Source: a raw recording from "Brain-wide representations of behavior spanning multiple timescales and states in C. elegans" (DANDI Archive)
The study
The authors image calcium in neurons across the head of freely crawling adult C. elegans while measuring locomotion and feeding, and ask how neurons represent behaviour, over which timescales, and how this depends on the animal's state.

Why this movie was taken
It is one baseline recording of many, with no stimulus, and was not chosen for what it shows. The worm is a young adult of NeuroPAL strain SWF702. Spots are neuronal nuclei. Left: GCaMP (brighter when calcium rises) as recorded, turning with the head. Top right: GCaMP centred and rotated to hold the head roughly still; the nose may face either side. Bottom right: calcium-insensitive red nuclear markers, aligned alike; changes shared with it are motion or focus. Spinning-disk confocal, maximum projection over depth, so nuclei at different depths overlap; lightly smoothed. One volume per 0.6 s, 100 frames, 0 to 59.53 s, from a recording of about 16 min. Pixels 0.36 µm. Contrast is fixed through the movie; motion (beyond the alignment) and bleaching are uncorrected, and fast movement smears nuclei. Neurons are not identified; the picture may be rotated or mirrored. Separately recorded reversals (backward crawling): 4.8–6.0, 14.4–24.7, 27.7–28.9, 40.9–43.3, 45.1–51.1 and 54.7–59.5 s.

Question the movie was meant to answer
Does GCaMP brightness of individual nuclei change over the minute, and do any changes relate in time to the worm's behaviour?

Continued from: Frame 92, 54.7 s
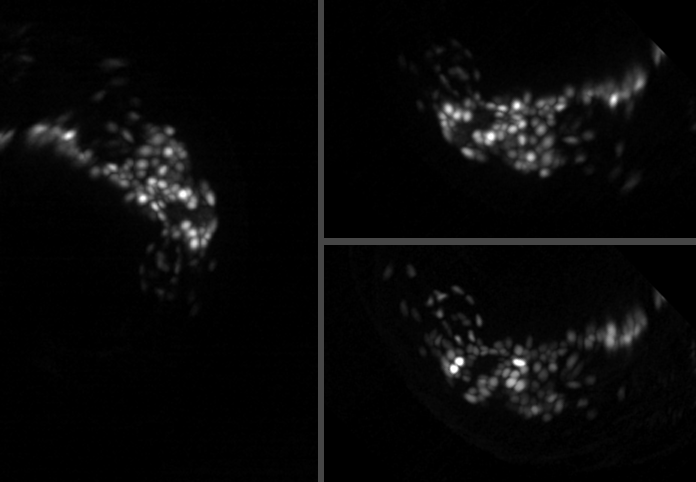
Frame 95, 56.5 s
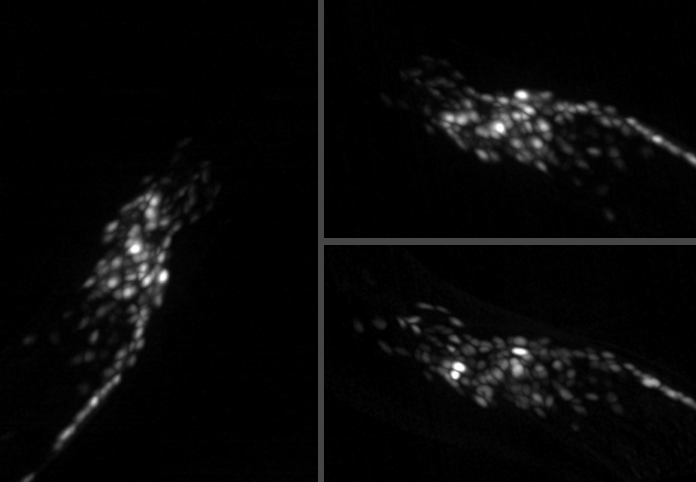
The worm's new reversal pulls its head and neck out of the ventral turn within about 1.8 s. The head swings far dorsally; the ventral cord goes from ventrally curved to nearly level by 55.9 s and slants dorsally by 56.5 s, while the nose hook opens only partly and later. This repeats the back-before-front order at 21.6-23.5 s and fits a backward wave, probably with dorsal A-type motor neurons taking over under AVA-type command as ventral head drive fades.

The ventral-edge nucleus had barely faded since the previous reversal and returns to the display ceiling in GCaMP by 56.5 s, without a comparable red gain. Only 3.6 s of forward movement separated the two reversals, so a slowly decaying reversal signal would look like this; the small change cannot be assigned to the dorsal bend. The mid-ganglionic nucleus also strengthens slightly, which fits its link to backing. The anterior-ventral nucleus keeps fading. The anterior ganglionic nuclei stand out less by 56.5 s as the hook opens, as turn-related calcium would, but reduced crowding and streaking could explain this.

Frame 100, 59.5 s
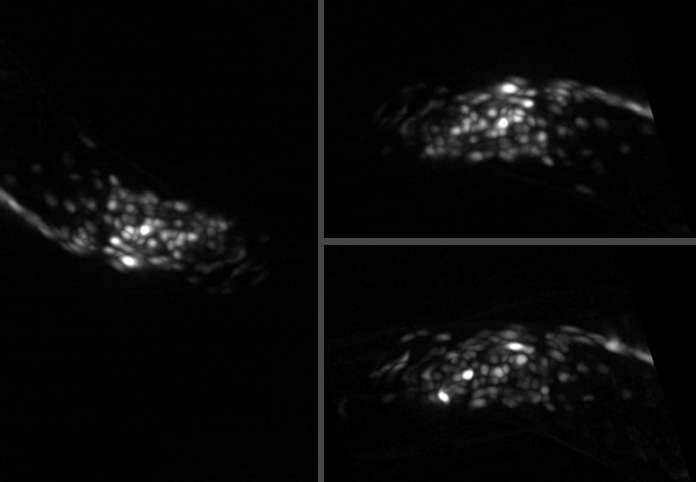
The backing worm carries its dorsal neck bend forward into the head, then begins straightening. The ventral cord curves more steeply dorsally by 57.7 s while the head holds its heading. At 58.3 s the cord is smeared across the body axis in both channels while many ganglionic nuclei stay fairly sharp; the head then swings far ventrally, and by 59.5 s the cord meets it at a shallower angle. The ventral nose hook has largely opened. This back-before-front order again fits a backward wave, with ventral A-type motor neurons probably starting to replace dorsal ones behind the neck.

The mid-ganglionic and ventral-edge nuclei stay the brightest in GCaMP through the bend and its relaxation, so neither tracks bend angle moment by moment. The anterior-ventral nucleus is back near its lowest level. The anterior ganglionic nuclei remain less prominent, consistent with turn-related calcium falling, though the opened hook also reduces crowding.

Over the minute, two opposed groups emerge. The ventral-edge nucleus, and less strongly the mid-ganglionic one, rise several seconds into long reversals and fade slowly. The anterior-ventral, dorsal-edge and posterior nuclei are bright in forward crawling and dim in sustained backing. These are graded, lagging changes, and no unidentified nucleus steps cleanly with every reversal.

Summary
Neurons in the worm's head ganglia select forward or backward crawling and bend the head and neck; GCaMP reports their calcium, smoothed and delayed. Over this minute the unstimulated worm repeatedly backed up and turned ventrally. It made a deep, omega-like ventral turn around a brief reversal (4.8-6.0 s), then backed for about 10 s (14.4-24.7 s), its tail sliding back past its head as it retraced its path. A new ventral turn followed, interrupted by brief backing (27.7-28.9 s). The worm reoriented dorsally by 33.7 s and crawled forward, with a bend passing from nose to neck (38.5-40.3 s). Three reversals followed (40.9-43.3, 45.1-51.1 and from 54.7 s), the first two ending in ventral turns. Bends during backing often appeared in the neck before the nose, as expected from A-type motor neurons under AVA-type command, although no cell was identified. Alongside these switches, two groups of nuclei changed in opposite directions: one brightened in long reversals, the other in forward crawling.

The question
Yes, with limits. The ventral-edge nucleus is dim to about 18 s, climbs from 19-20 s, roughly doubles by 24.7 s, stays high to 32 s, fades in forward crawling (low at 37-45 s) and rises again from about 47 s. The mid-ganglionic nucleus varies in the same direction by roughly 40%. An anterior-ventral nucleus does the reverse: low during the long reversal, at the display ceiling at 38-41 s, and down about three-quarters by 58 s. The posterior bright nucleus, its neighbour and the dorsal-edge nucleus dim in the long reversal and recover after 31 s; the neighbour starts falling within about 1 s of its onset. Red signal does not follow these changes. The rises follow recent backing, smoothed over several seconds, rather than individual bends. In another unstimulated worm of the dataset, ventral-edge nuclei likewise brighten over several seconds of backing and fade over about 10 s. Still, six reversals in one minute make chance agreement hard to exclude, peaks clipped by the display are minimum estimates, and overlap and smearing (severe at 45.7 s) prevent identification.

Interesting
1. Ventral bending followed all five completed reversals. At 42.7 s the nose hooked ventrally before backing ended, so head-turn drive may be partly independent of the backing command. I am fairly sure of the bends, less so of the mechanism. Score turn direction and onset over the full recording, then silence SMDV or RIV.

2. The ventral-edge nucleus rose in the 10 s and 6 s reversals but not in those of 1.2 s (4.8-6.0 s) or 2.4 s, and it outlasted backing by several seconds. It may integrate reversal duration or hold a memory of recent backing; AVA calcium also peaks near the end of backing and decays slowly (PMC8439659). Confidence is fairly high for the change, low for identity. Identify it by NeuroPAL and compare its size and decay with reversal length over all 16 minutes.

3. The anterior-ventral nucleus rose from 35.5 s, before the dorsal head bend, and stayed bright about 4 s into later backing episodes. Pumping was also slowest then (0.3-0.5 per second at 30-42 s, 1.0-1.7 at 42-54 s), so forward drive and feeding state are confounded here. Confidence is moderate for the forward link. Fit red-corrected three-dimensional traces with velocity, head bend and pumping together.

